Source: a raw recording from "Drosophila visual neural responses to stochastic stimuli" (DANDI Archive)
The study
The authors image neurons of the motion-detection circuit in the optic lobe of living fruit flies by two-photon microscopy during visual stimulation. They alter ion channel expression in single cell types to ask how the timing of excitatory and inhibitory inputs relates to the speed tuning of the direction-selective T4 and T5 cells.

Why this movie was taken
It is one of many recordings collected to measure the response dynamics of individual cell types, with and without manipulation. This is a female control fly (Mi4_GC6f, no manipulation listed). Mi4 neurons, inhibitory medulla inputs to T4, carry GCaMP6f, which brightens as calcium rises (excitation 930 nm). One grayscale fluorescence panel; scale not recorded. The session used visual stimuli, but what was shown during this clip, and when, is not stored. The clip is an excerpt (raw frames 3477-4256 of 10105), 4 raw frames averaged per movie frame: 195 frames, about 0.31 s apart, 0 to 59.69 s, assuming the stated 13 Hz (the series header says 3 Hz, taken to be an error). Frames appear already motion-corrected, which can leave black margins and jumps; 1 px smoothing, fixed contrast, no bleaching correction. Horizontal stripes or uniform flicker are probably stray stimulus light. The clip was not chosen for its content and may be uneventful.

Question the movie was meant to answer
Does the calcium signal of Mi4 neurons change over the recording, and if so where, when and with what time course?

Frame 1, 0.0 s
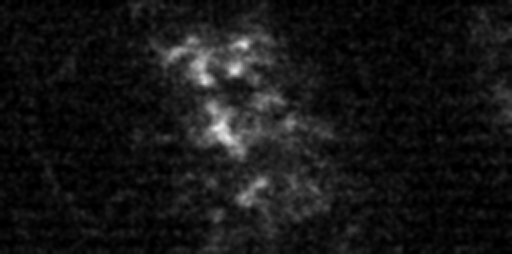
Mi4 neurons repeat once per visual column in the medulla, so the patches of GCaMP6f signal here are probably arbors and varicosities of several neighbouring Mi4 cells cut by one optical plane. From other work, Mi4 is a GABAergic ON cell: a light increment, relayed from photoreceptors through lamina and medulla neurons, depolarises it, opens voltage-gated calcium channels and drives GABA release onto T4 dendrites in medulla layer 10. Its calcium response is slow and fairly sustained, and this delayed inhibition, spatially offset from T4's faster excitation, is thought to help suppress non-preferred motion. The recording asks how calcium in control Mi4 cells changes over time, a baseline for asking whether altered channel expression shifts that timing and T4 speed tuning.

At the start, the Mi4 neurites already carry detectable signal, strongest in compact swellings grouped at one end of the labelled strip and in an elongated process near its middle, with fainter arbors beside and beyond them. The bright sites may hold more calcium, but more indicator, thicker neurite or better focus would look the same. One frame therefore cannot separate rest from response; changes at each varicosity against its own starting level will.

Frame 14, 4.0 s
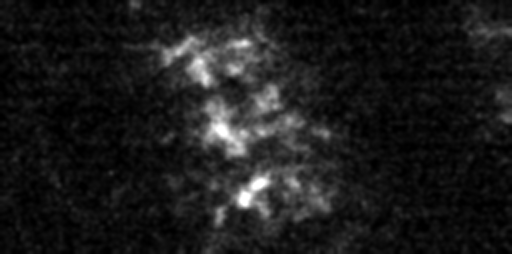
One Mi4 arbor raises its calcium. The paired varicosities at the end of the strip opposite the initially bright cluster rise only slightly up to 1.2 s, climb through 1.8 s to a clear high by about 2.5 s, and stay there to 4.0 s. The cluster at the other end does not follow, and its puncta lose about half their signal by 3.4 s, so a change in the whole field's brightness cannot explain the rise, though a slight tilt in focus still could.

Mi4 cells sample neighbouring points in visual space, so one column's cell was probably depolarised, by local light or by release from inhibition. Fine background stripes, probably stray stimulus light, are present throughout at a steady level, with no visible light step when the pair climbs. GCaMP6f can rise within a few hundred milliseconds, so a climb of over a second followed by a plateau suggests sustained calcium entry, fitting Mi4's slow, low-pass response [PMC7069908].

At 4.0 s the middle process, several fainter arbors and the cluster's puncta brighten together; one frame cannot tell a shared response from a focus shift.

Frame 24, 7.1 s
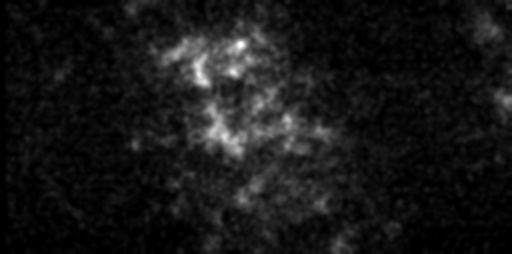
The Mi4 arbor that had raised its calcium now loses it, soon after the stimulus light seems to change character. The fine background stripes give way at 4.3 s to coarse, irregular flicker of nearly the same mean level. The paired varicosities stay high through 4.6 s, fall steeply between 4.9 and 5.5 s, and are barely above their surroundings at 7.1 s. The cluster at the opposite end keeps its 4.0 s level and the side branches beyond the middle process even gain signal, so the loss is local and bleaching is an unlikely cause. Probably sustained drive to this column weakened or inhibition increased under fluctuating light; calcium channels would then close and pumps and exchangers clear the calcium. A drop within about half a second after a plateau is compatible with GCaMP6f's off-kinetics.

Focus still competes: the fainter arbors beside the pair also dim, and a partial recovery at 6.5 s is shared with the middle process and its side branches. The shared brightening at 4.0 s lasted to 4.6 s in the middle process and cluster, so it was more than a one-frame flicker.

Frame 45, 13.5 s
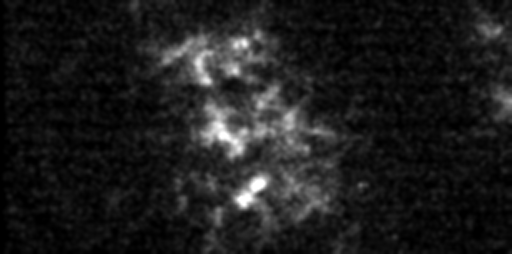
The same Mi4 arbor raises its calcium a second time, as the background light returns to its steadier pattern. The coarse flicker stops and fine stripes are back by 9.5 s. The paired varicosities, low through 9.2 s apart from small bumps, are about twice as bright by 10.2 s, remain raised at 11.4 s, sag at 12.3 s and reach their highest level of this interval at 13.5 s. The cluster at the opposite end instead dims from 10.5 to 12.3 s, then returns to much the same shape and level as at 7.1 s. With that cluster matched, the pair is still far brighter, which favours calcium over focus, although a tilt may contribute to the dip at 12.3 s.

This column's cell was probably depolarised again, reopening calcium channels and, presumably, renewing GABA release onto T4. The stray light is steadier here but hardly brighter on average, so a simple light increment is not shown; steady light at this cell's point in space, or relief from inhibition recruited by flicker, would also fit. The middle process and the faint arbors beside the pair rise more modestly, perhaps reflecting weaker drive to neighbouring Mi4 cells.

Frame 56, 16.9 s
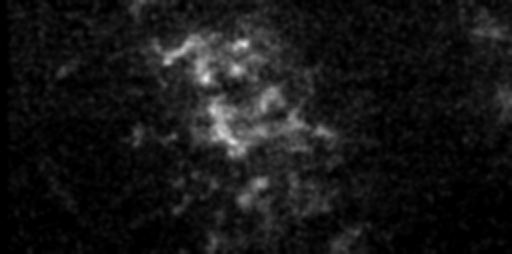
The Mi4 arbor ends its second calcium episode much as it ended the first, again just after the background light turns from fine stripes to coarse flicker, here at about 14.5 s. Its paired varicosities peak at about 14.2 s, are still raised at 14.8 s and fall steeply by 15.4 s. They rebound partly at 16.0 and 16.3 s, just after a bright moment in the flicker at 15.7 s, then sink to their lowest level of the interval at 16.9 s. Two raised periods lasting seconds, each with a fast fall after the same change in light, suggest that sustained drive to this column depends on the stimulus. When it drops, calcium channels close and calcium is cleared. GABA release onto T4 presumably falls too.

The cluster at the opposite end largely keeps its level, and both varicosities remain recognisable in place, which favours calcium over lost focus. The middle process also peaks at 14.2 s but declines more gradually, and separate arbors at the far edge fade after 14.5 s. Neighbouring Mi4 cells may share part of the input, though small focal drift could contribute.

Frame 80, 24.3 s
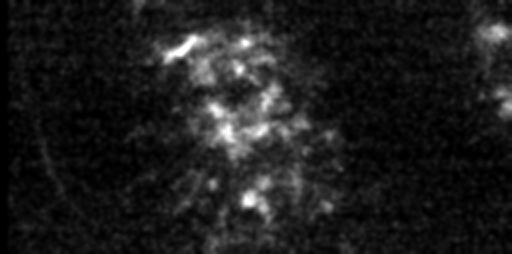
The same Mi4 arbor raises its calcium a third time, abruptly but less fully than before. Its paired varicosities are low through 18.8 s, step up at 19.1 s, reach a modest high at 20.3 s, sag from about 21 to 22.5 s and recover part of the way by 23.4 s, staying well below the earlier two plateaus. Fine background stripes replace coarse flicker from 19.4 s and persist through both the high and the sag. This is the third time the pair has brightened around that change, which points to a stimulus-dependent drive.

The start is not private to this column. The cluster's puncta and the far-edge arbors also step up at 19.1 s and stay raised to about 20.3 s before falling back, so shared input or a plane shift contributed. The cluster is dim by 23.1 s while the pair is again raised, which still favours some calcium specific to this column.

The broad brightening at 24.3 s is less likely to be a shared Mi4 response. A thin curved neurite, fine branches and new puncta appear as the pair changes shape. Tissue movement has probably brought a slightly different plane into focus, so the pair's level here cannot be read as calcium alone.

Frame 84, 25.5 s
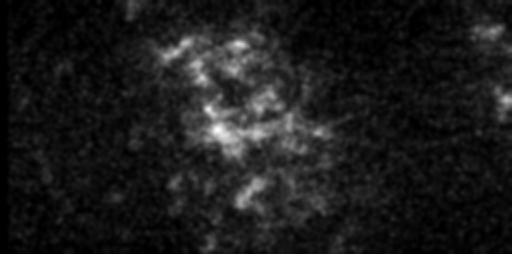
The Mi4 arbors pass through the focal plane while the balance between them begins to shift away from the followed column. The background turns from fine stripes to coarse flicker by 24.6 s. The pair then dims over about a second, more gradually than the abrupt falls that ended its first two episodes, and still stands above its surroundings at 25.5 s. The side branches beyond the middle process do the opposite: their distal punctum doubles in signal at 24.6 s and the branch is brightest near 25 s. Their Mi4 cell may gain drive, or lose inhibition, under fluctuating light, as side branches also did after the first such change.

Movement limits that reading. The thin curved neurite fades steadily after 24.3 s and is nearly lost by 25.2 s, the fine branches beside the paired varicosities break up, and the pair changes from a round swelling with a tail into an oblique, joined form. This supports the view that tissue movement caused much of the brightening at 24.3 s. The cluster fades alongside the pair, so the pair's loss is not specific to it. The middle process holds up better to 24.9 s.

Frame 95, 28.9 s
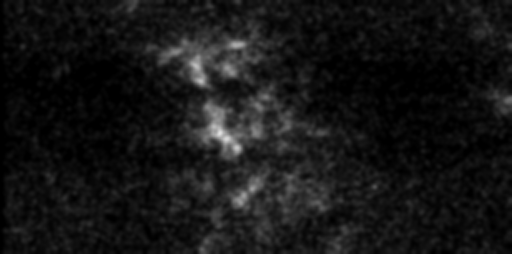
The third raised period in the Mi4 arbor followed so far gives way to fluctuation rather than a clean switch-off. Its paired varicosities still stand out through 26.8 s, drop by 27.1 s and are faintest at 27.4 s. They then recover to their 26.2 s level by 28.0 to 28.6 s, before falling again at 28.9 s. The background flickers coarsely throughout, and the pair's dip and recovery follow a dark and then a bright moment in that light by about 0.3 s. This is what an ON cell would do if brief light changes were nudging its calcium channels open and shut around a lowered mean.

The cluster's puncta and the middle process peak together at 26.8 s, while the pair merely holds. Almost every arbor then dims through 27.4 s, so part of the fall is shared input or focus, not this column alone. By 28.9 s the middle process persists, but its side branch has broken up and the far-edge arbors have nearly faded. Neighbouring Mi4 cells may be losing calcium too, but the patchy loss fits tilt equally well, and the darker background across those rows may exaggerate it.

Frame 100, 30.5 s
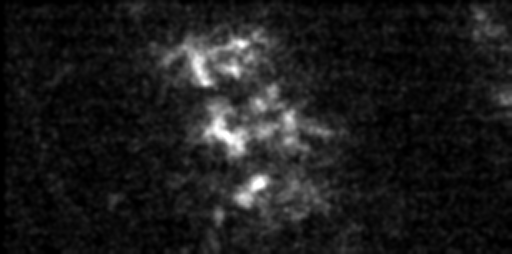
Several Mi4 arbors probably raise their calcium together here, with the opposite cluster leading the paired varicosities. All are dim at 29.2 s. Puncta in the cluster and parts of the middle process brighten by 29.8 s, while the pair is still low. The pair climbs at 30.2 s and is strongly raised at 30.5 s, when the cluster's bar-shaped neurite, the middle process and its side branches are also high. A shared drive could depolarise neighbouring columns and open their calcium channels, with different lags if each column's input changed at a different time.

The background turns from coarse flicker to fine stripes at 29.5 s, as it did around the pair's second and third rises, so the pair's drive appears tied to the stimulus. The stray light becomes steadier rather than brighter on average, and the spaces between arbors stay dark, so it cannot account for the rise directly. The neurites shift shape from 29.2 to 29.8 s, so focus contributes. Even so, the bar and middle process look much as they did at 28.9 s yet are brighter, which favours calcium. Whether the rise persists will help decide.

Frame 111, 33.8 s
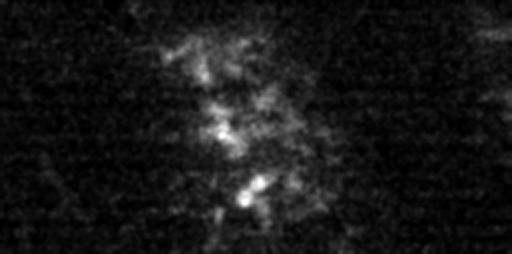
The paired varicosities hold their calcium high for over three seconds, so the rise that began near 30.2 s has become a sustained episode, their fourth. They stay bright from 30.5 through 33.8 s, with a modest dip at 32.0 s, while the background keeps its steady fine-striped pattern. This is consistent with continued depolarisation of that column's Mi4 cell, calcium entry balancing clearance and presumably prolonged GABA release onto T4. The middle process also stays raised until 33.2 s and is lower at 33.8 s.

The opposite cluster does not keep pace: its puncta and bar-shaped neurite fade by 31.7 s, partly recover at 32.6 s and are dim again at 33.8 s. That weakens the earlier reading of a shared response, at least for the cluster. Focus may drive part of its fluctuation: an oblique branch is clear there at 31.7 s while the bar is faint. By 33.8 s the oblique branch has faded too, so a plane swap does not explain that later loss. A far-edge arbor brightens to 31.4 s before fading, and the side branches fade overall after a second bright moment at 32.9 s, from falling calcium or depth drift.

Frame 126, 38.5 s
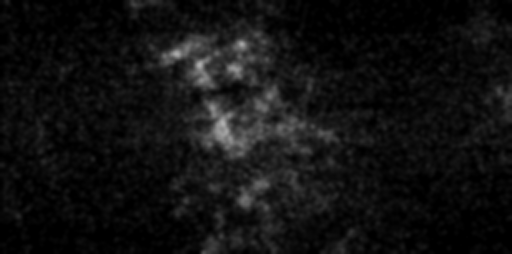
The paired varicosities end their fourth calcium episode after about six seconds, and the other arbors then dim together. The background turns from fine stripes to coarse flicker at 34.5 s. The pair stays high to 35.1 s, eases through 35.4 and 36.3 s, drops steeply by 36.9 s and is barely above its surroundings at 37.5 and 38.5 s, apart from a brief bump at 38.2 s. The slow sag then quick fall suggests that drive to this column weakened before it ended, leaving calcium clearance to dominate and presumably relieving T4 of this column's GABA. The fall again follows the change in light, here by nearly two seconds.

The middle process is still bright at 36.9 s, so the pair's fall came first and is local. From 37.5 s the middle process loses about a quarter of its signal by 38.5 s, keeping its outline, but the cluster loses about as much and the side branches lose even more. The background is also darker then. A loss this widespread could be shared input falling with dimmer light, or focus, and does not show that neighbouring columns lose their input one after another.

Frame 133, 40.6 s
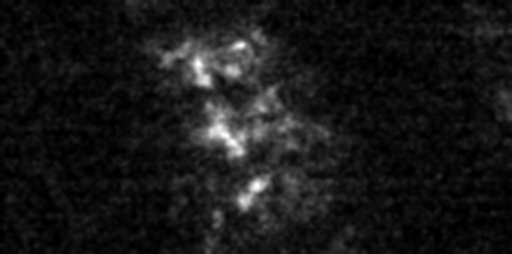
Several Mi4 arbors raise their calcium nearly together, beginning the fifth raised period in the paired varicosities. The pair, the middle process and the cluster's puncta are all low from 38.8 to 39.4 s. The cluster's puncta and bar-shaped neurite brighten sharply at 39.7 s with the middle process, just after the flickering background passes its darkest moment. The pair gains less at first, is clearly brighter by 40.0 s and is still climbing at 40.6 s. Rises within about 0.3 to 0.6 s are compatible with GCaMP6f reporting rapid calcium entry, so returning light probably depolarised neighbouring columns, presumably renewing GABA release onto T4.

Fine stripes replace the flicker at 40.0 s, as they have around the pair's previous rises, and the pair alone goes on climbing while the cluster's puncta begin to slip. The spaces between arbors stay dark, so stray light cannot account for the rise directly. The cluster's outer oblique branch and the far-edge arbors do not brighten, which also argues against a field-wide gain. The pair and middle process largely keep their outlines from 39.4 s, favouring calcium, although small shape changes in the cluster leave some role for focus.

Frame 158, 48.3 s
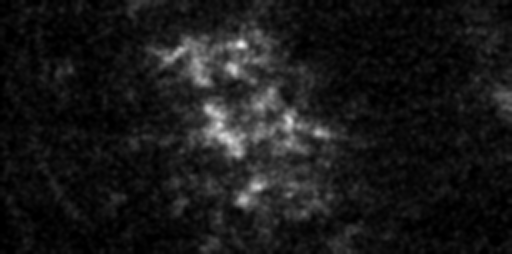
The paired varicosities end their fifth calcium episode while neighbouring arbors gain signal, so drive seems to shift between columns. The pair stays high from 40.6 through 44.6 s and has dropped sharply by 45.8 s, beginning just after the background turns from fine stripes to coarse flicker at 44.6 s. It then rebounds briefly at 47.7 s, after bright moments in the flicker, and is low again at 48.3 s. A plateau of about four seconds followed by a fall within 1.5 s resembles its earlier episodes: sustained depolarisation of this column probably ended and calcium was cleared, presumably reducing GABA release onto T4.

The side branches beyond the middle process brighten from 44.6 s, are strongest near 47.1 s and stay raised at 48.3 s, with a distinct distal punctum. The cluster's puncta roughly double from 44.3 to 47.4 s. The gain begins with the same change in light that precedes the pair's loss, so their Mi4 cells could be receiving light, or losing inhibition, when the followed cell is not. Opposite changes rule out bleaching or a field-wide gain, but tilt could dim one arbor while sharpening another.

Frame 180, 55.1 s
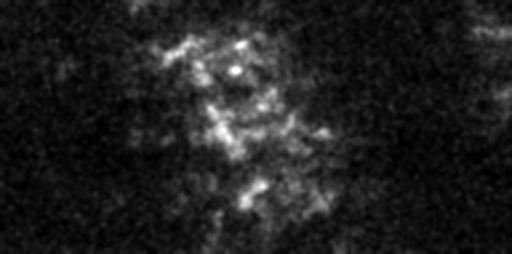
The paired varicosities raise their calcium for a sixth time, again for several seconds and again as the background turns from coarse flicker to fine stripes at 49.5 s. The pair flickers up at 48.9 s, is dim at 49.5 s, clearly up by 50.5 s, strongly raised from 51.7 through 54.5 s, and partly down by 55.1 s, just after the flicker resumes at 54.8 s. Depolarisation of this column's Mi4 cell probably resumed under steady light, with calcium entry matching clearance on the plateau and then weakening, and GABA release onto T4 presumably following. The cluster is dimmer at 52.9 s while the pair is near its peak, so a field-wide gain cannot explain the rise.

The side branches fade by 49.2 s and stay mostly weak, apart from a brief gain near 51.4 s, until 54.8 s. Then the distal punctum and, by 55.1 s, the cluster's two compact puncta reappear as the pair dims. Their switches fall within a frame or two of the changes in light, which supports neighbouring columns being driven in alternation. The puncta return in nearly their 48.3 s form, so tissue movement back to that plane may contribute.

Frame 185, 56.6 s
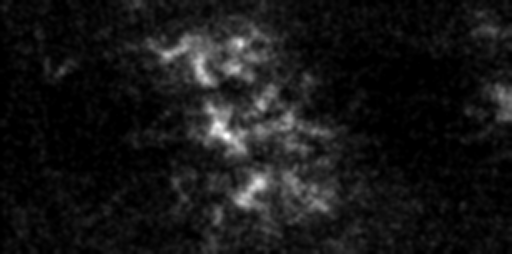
The sixth raised period in the paired varicosities lingers rather than switching off. The pair holds near its 55.1 s level through 55.7 s, dips at 56.0 s, regains signal at 56.3 s and is modestly lower but still clear of its surroundings at 56.6 s. The background is flickering coarsely, as it was when earlier episodes ended. This column's Mi4 cell probably keeps some calcium entry, and presumably some GABA release, as it did late in the third episode.

The cluster's inner punctum and the side branch's distal punctum lose their compact form within 0.3 s while keeping much of their signal, and the cluster's bar-shaped neurite becomes more continuous. A thin fibre beyond the side branches shows briefly at 56.0 s. Such quick exchanges of form fit tissue movement, so part of the puncta's brightness at 55.1 s may come from the plane, but this does not exclude a real gain when the light changed. From 55.4 s the puncta, the side branches and the middle process all ease back toward lower levels, so falling calcium in neighbouring cells is possible too; the pair's hold argues against bleaching.

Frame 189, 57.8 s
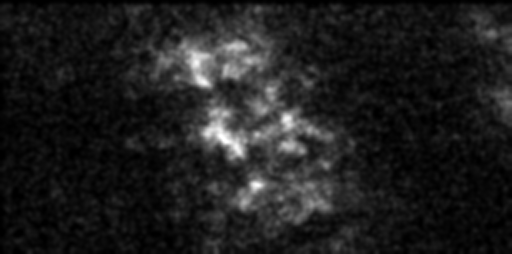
The Mi4 column followed throughout lets its sixth raised period sink further, in step with the flickering light. The paired varicosities weaken after 56.6 s, when the background is at its darkest of the interval, are lowest at 57.2 s and recover only in part by 57.8 s, mainly in the varicosity nearer the middle process. Calcium entry into this Mi4 cell has probably fallen without stopping, as in its third episode; a dip within about half a second of dimmer light suits an ON cell.

The arbors also move through the focal plane, and the cluster shows it best: its oblique outer branch is sharpest at 57.2 and 57.5 s and blurred at 56.9 and 57.8 s, when the bar-shaped neurite stands out, and the middle process changes outline in step. A swap within 0.3 s and back again fits two alternating planes better than calcium passing between branches.

Between the similar views at 56.9 and 57.8 s, the middle process, the side branches' puncta and one of the paired varicosities are brighter at the later time. Shared depolarisation of neighbouring columns may be starting as the light brightens, but a single frame cannot establish that.

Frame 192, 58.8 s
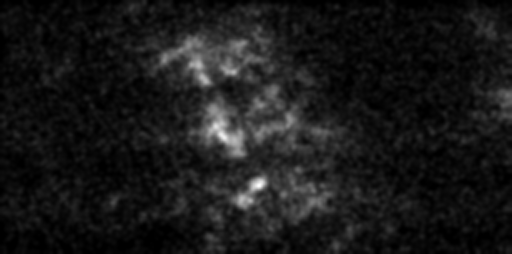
The paired varicosities regain calcium briefly, just after the flickering background light brightens. Both varicosities are bright at 58.2 and 58.5 s, the outer one having gained most, following bright moments in the light at 57.8 and 58.2 s; they remain distinct at 58.8 s but have lost about a fifth of that level. A rise about 0.3 s behind brighter light fits renewed depolarisation of this column's ON cell, with renewed calcium entry and presumably some GABA release. The cluster's oblique branch is visible again from 58.2 s, as it was at 57.2 s when the pair was at its lowest. If that branch marks a similar plane, the pair's higher level favours calcium, though focus remains a partial explanation.

The neighbouring arbors do not hold the gain seen at 57.8 s, so any shared depolarisation was brief. The side branches' puncta lose their compact form by 58.2 s and are fainter at 58.8 s, probably partly through a plane change. The middle process keeps its general outline but dims from 58.5 s, as does the cluster's bar-shaped neurite, so falling calcium there is possible. The pair's hold above its 57.2 s low argues against bleaching.

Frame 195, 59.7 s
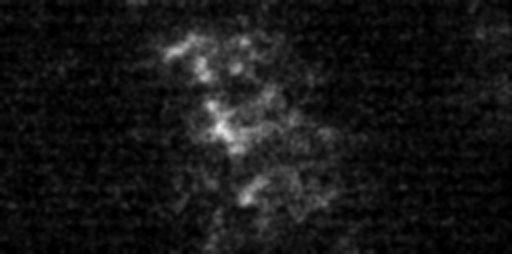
The followed Mi4 column loses calcium again as the clip ends, and its sixth raised period has all but closed. The paired varicosities dim from 58.8 through 59.7 s to about their level at 0.0 s, fusing into an oblique form in which the outer one becomes the brighter, so movement contributes. The middle process keeps its level and sharpens. The cluster's oblique branch blurs at 59.4 s and returns, again marking plane changes.

Over the whole clip, the pair's rises began near 1.5, 9.5, 19, 30, 40 and 50 s, each mostly lasting about four to six seconds. The background alternates on the same cycle, about five seconds of steady fine stripes, when the pair is high, and about five of coarse flicker, when it falls. This makes a repeating visual stimulus far more likely than spontaneous activity. The mean stray light hardly differs between the two, so what favours this cell is not simply more light. Within the flicker the pair still follows brighter moments by about 0.3 s, as expected of an ON cell. Sustained Mi4 calcium would presumably give T4 similarly prolonged inhibition. Stripes begin to return by 59.4 s, but no new rise is yet visible in the pair.

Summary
Mi4 cells repeat once per medulla column. From other work, they are depolarised by light increments and release GABA onto T4 dendrites [PMC5435463], providing slow, low-pass inhibition that helps shape direction selectivity [PMC7069908]. GCaMP6f reports the calcium that accompanies this activity.

One arbor, a pair of varicosities, repeatedly raised its calcium, in time with the stimulus light. The background alternates between about five seconds of steady fine stripes and about five of coarse, irregular flicker, with a period near ten seconds. The pair's rises began near 1.5, 9.5, 19, 30, 40 and 50 s, around each return of the stripes after the first, and it fell within about one to two seconds of each change to flicker. Falls were steep near 5.2, 15.2, 36.7 and 45.5 s, but slow and uneven near 27 s and from 55 to 59.7 s. Calcium entry probably matched clearance on the plateaus, then dropped as sustained drive ended.

Neighbouring arbors behaved differently. The middle process rose only slightly with the pair, while the distal side-branch punctum and, less consistently, the cluster's puncta were brighter during flicker. Tissue movement repeatedly changed which neurites were in focus, most clearly at 24.3 s and from 56 to 59 s.

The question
Largely yes. Calcium very probably changes in the paired varicosities: above background, their signal roughly doubles in five of the six striped periods and rises about 1.5-fold in the third. Rises typically take from half a second to two seconds and plateau for several. Peaks reach the top of the display range, so these sizes are minimums and small changes in peak height would be missed, but nothing suggests progressive loss. The other arbors' different behaviour excludes bleaching or a field-wide gain as the main cause. Elsewhere the answer is weaker, because focus changes mimic responses. The stray light gives only a rough stimulus clock: it shows when the pattern changed, not what this column saw, and all durations depend on the assumed 13 Hz rate.

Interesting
First, the pair is high in steady light and low in flicker, though mean stray light is nearly equal (about 60 and 64 raw units). Steady light may suit this slow ON cell's own point in space, or flicker may recruit surround or other GABAergic inhibition. I am confident of the link to the stimulus, not of its mechanism. Aligning the full recording to stimulus logs, and comparing steady and flickering light of matched mean, would test it.

Second, within the flicker the pair brightens about 0.3 s after brighter stray light (correlation about 0.6, against less than 0.3 for nearly all mismatched periods). This is the sign expected of an ON cell. The cluster's oblique branch and one far-edge arbor instead dim about 0.6 s after brighter light. Confidence is moderate for the pair and lower for the others. Reverse correlation against the true stimulus, at the full frame rate, would give each cell's filter.

Third, the distal side-branch punctum was brighter in flicker than in the neighbouring striped periods in five of six cycles, opposite to the pair. Neighbouring columns may be driven in alternation, or stimulus-linked movement may shift the plane, although the cluster's plane-sensitive branches did not follow the cycle. Confidence is low to moderate. Receptive-field mapping with a calcium-insensitive marker would separate them.

